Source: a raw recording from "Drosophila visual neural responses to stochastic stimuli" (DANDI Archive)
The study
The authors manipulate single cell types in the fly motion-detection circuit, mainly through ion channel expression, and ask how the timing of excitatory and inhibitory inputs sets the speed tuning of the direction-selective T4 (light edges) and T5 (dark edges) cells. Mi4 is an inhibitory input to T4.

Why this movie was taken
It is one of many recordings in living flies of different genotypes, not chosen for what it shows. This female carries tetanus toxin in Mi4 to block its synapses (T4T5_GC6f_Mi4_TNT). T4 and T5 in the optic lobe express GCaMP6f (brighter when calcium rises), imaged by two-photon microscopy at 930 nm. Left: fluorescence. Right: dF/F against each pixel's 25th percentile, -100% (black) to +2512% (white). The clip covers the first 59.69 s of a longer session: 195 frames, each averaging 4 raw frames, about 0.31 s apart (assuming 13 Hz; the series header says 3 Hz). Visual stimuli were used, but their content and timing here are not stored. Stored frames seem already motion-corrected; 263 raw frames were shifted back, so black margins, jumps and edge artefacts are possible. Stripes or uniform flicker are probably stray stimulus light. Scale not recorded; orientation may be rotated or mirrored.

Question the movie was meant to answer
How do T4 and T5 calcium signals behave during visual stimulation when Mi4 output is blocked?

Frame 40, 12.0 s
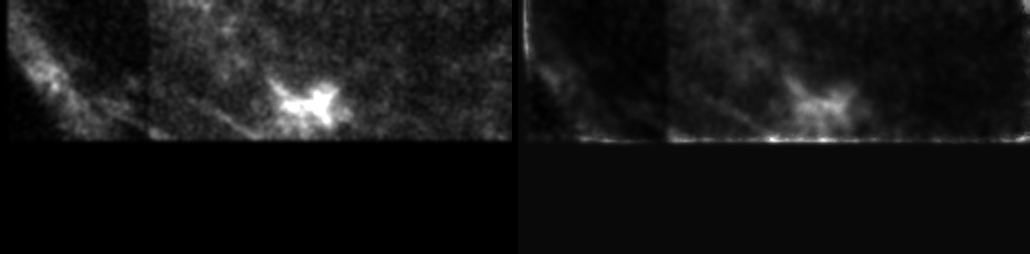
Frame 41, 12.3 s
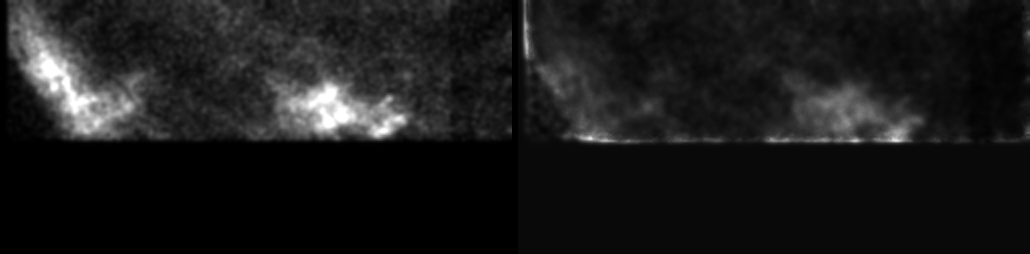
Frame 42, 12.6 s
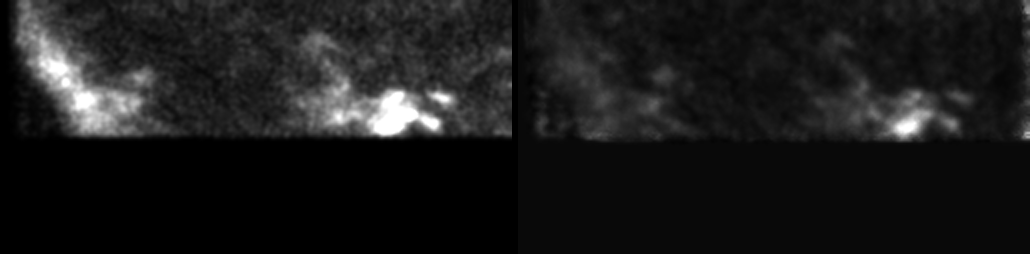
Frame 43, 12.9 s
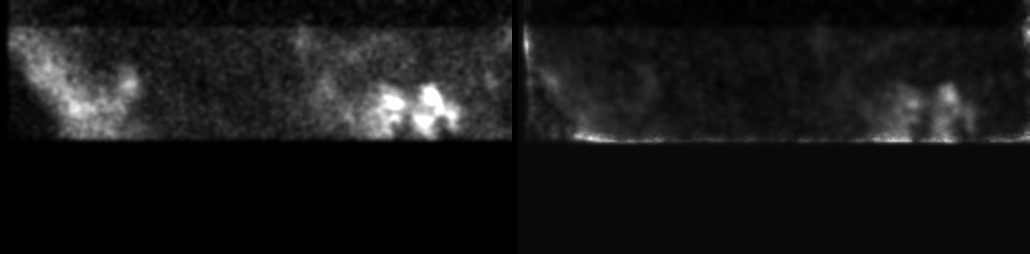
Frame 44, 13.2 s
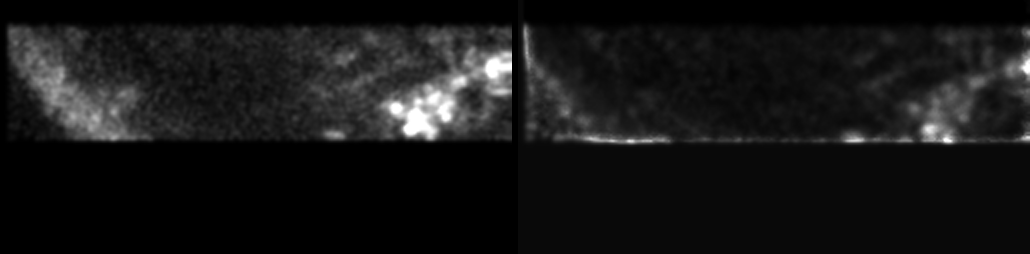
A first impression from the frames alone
The four bouts pair off by direction and by strength, like a direction-by-contrast stimulus design. Frames and notes: activity runs outward at about 10.8-13.5 s and 23.7-25.8 s, and toward the rind at 33.8-35.4 s and 46.8-47.7 s. Within each pair, the first bout comes with a bright rind and a thin process lit between rind and neuropil (12.0-12.6 s and 35.1 s). The second has a dim rind and no such process in the frames shown (24.6-24.9 s and 47.7 s). The bouts are spaced roughly 10-13 s apart. Established: T4 prefers light edges, T5 dark edges, and their axons sort by direction into separate lobula plate layers. Inference: two directions crossed with two contrast polarities would give this order, so the movie might separate T4-dominated from T5-dominated bouts even though both carry one indicator. Four bouts can form such a pattern by chance, and focus differs between them.

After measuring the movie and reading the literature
Four activity sweeps fit light and dark edges
Four waves of activity in this fly's motion-detecting cells are most likely answers to a bright edge, then a dark edge, crossing the screen one way and then back, since the image background brightens and darkens on the same schedule in all six flies; the curved 'rind' that brightens with the bright edges may be the dendrites of the light-edge cells rather than cell bodies.

T4 cells answer moving light edges and T5 cells dark edges, but one indicator in both usually mixes them. The first reader suspected a direction-by-polarity design behind four bouts in a Mi4-silenced fly. That is probably right, though the stimulus log that would prove it is not stored.

The bouts are travelling fronts near 12, 24, 35 and 47 s. The first two run outward and the last two return; all four hold on coarse tiles that avoid counting correlated neighbours. Bouts 1 and 3 are stronger. The 'rind' rises 4.5- and 3.2-fold in them but 1.28-fold in bout 2, while the neuropil rises 5.5-fold; bout 4 is too weak to tell much. The thin process gives the four highest ridge scores of 195 frames, all in bouts 1 and 3.

The recordings contain a photometer. The image floor steps up with bouts 1 and 3 and down with 2 and 4 in all six flies. In three the step is the same in dim and bright tissue, as stray screen light would be; in the control 3092 it is faint. Inference: light, dark, light, dark.

Replication is good but incomplete. Bouts 1 and 3 appear in six of six flies, bouts 2 and 4 clearly in four. Reversal is significant on both sides in four of six; 3381 shows no reliable direction, and 3157 reverses only in the finer fit.

The 'rind' may be mislabelled. At fixed positions, activity runs along it and reverses with the edge in the main movie (rho 0.87, -0.87) and in 3092 (-1.00, 0.97), but not in 3381 (-0.54, -0.84), and the main-movie lag is about one frame. A layer of T4 dendrites in the proximal medulla is the better reading, about 70%; cell bodies remain possible. The thin process as T4 axon is untested.

The weak dark-edge bouts should not be credited to Mi4: control 3092 shows the same imbalance, and control 2950 leans the other way. Planes were not matched.

Could processing have made this? Averaging four frames limits timing to 0.31 s and blurs the rind wave. Motion correction blanks frames near the bouts, and saturation hides the true bout-1 peak. A shift cannot carry a front across fixed tissue, and little-shifted 3157 shows the bouts. The clip holds one trial per condition.

The biology is known: polarity preferences are reviewed in PMC7069908, T4 dendrites are placed in the proximal medulla in PMC5582866, and PMC13211874 began its T4/T5 recordings with such edges. The source paper could not be opened. What remains is practical: these clips can be labelled by polarity and direction from their own pixels.

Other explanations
Chance among spontaneous bouts: about 1%. Against: floor steps in 6 of 6, bouts 1 and 3 in 6 of 6.
Another stimulus with the same luminance order, such as a wide bright bar with leading and trailing borders: about 7%. It still gives ON then OFF edges one way, then back; these data cannot separate it.
Motion or focus as source of the pattern: about 2%. For: large shifts and blanks at bouts. Against: bouts recur in little-shifted 3157; in bout 2 the band stays at 1.28x while neuropil rises 5.5x. Focus may still scale amplitudes.
Stray light as source of fronts or rind: about 2%. It is flat and lasts about 10 s; fronts are local and brief.
'Rind' = cell bodies: about 25%. For: edge position; nearby round spots, one ring-like in frame 78; sub-frame lag; no reversal in 3381. Against: ordered, reversing wave in main and 3092; no dark-edge share in main bout 2.
Mi4 block weakens the dark-edge response: about 3%. Against: control 3092 has the same imbalance (0.45, 0.23, 0.44, 0.24). Control 2950 leans the other way in top-decile peak (62 vs 71, 52 vs 65); 3157 leans mildly to light (67 vs 56, 103 vs 67). Imaging plane is simpler. But 3 TNT flies against 3 controls in unmatched planes cannot settle it.

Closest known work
Nearest opened: PMC13211874. Same: T4/T5 recordings always began with ON and OFF edges in four directions, used to tell T4 from T5 terminals. Differs: other study, 20 deg/s, C2/C3 block. 
PMC7069908 (opened): T4 answers ON edges, T5 OFF edges (Maisak et al. 2013, reviewed); Mi4 block reported without effect on directional behaviour. Differs: cell-specific drivers. 
PMC5582866 (opened): T4 dendrites in the most proximal medulla, T5 dendrites in the innermost lobula. 
PMC5047565 and PMC8371135: seen in search, not opened.
Left as new: only that these unlabelled clips can be assigned polarity and direction from their own pixels.

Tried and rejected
Band centroids: cropped positions change during 3092 bout 3, so replaced by timing at fixed positions. Fine-block direction p values: optimistic, so repeated on coarse tiles. First ridge detector: captured by the bright spot. Darkest-3% floor: could hold tissue signal, so additivity tested. Floor crossing times: too noisy for edge speed; 3092 second fall crosses early, at 42.5 s. TNT against control amplitudes: planes unmatched, not used. 3092 band in bout 2 rose 1.95x (z 2.5), so 'light-only' is not strict there.

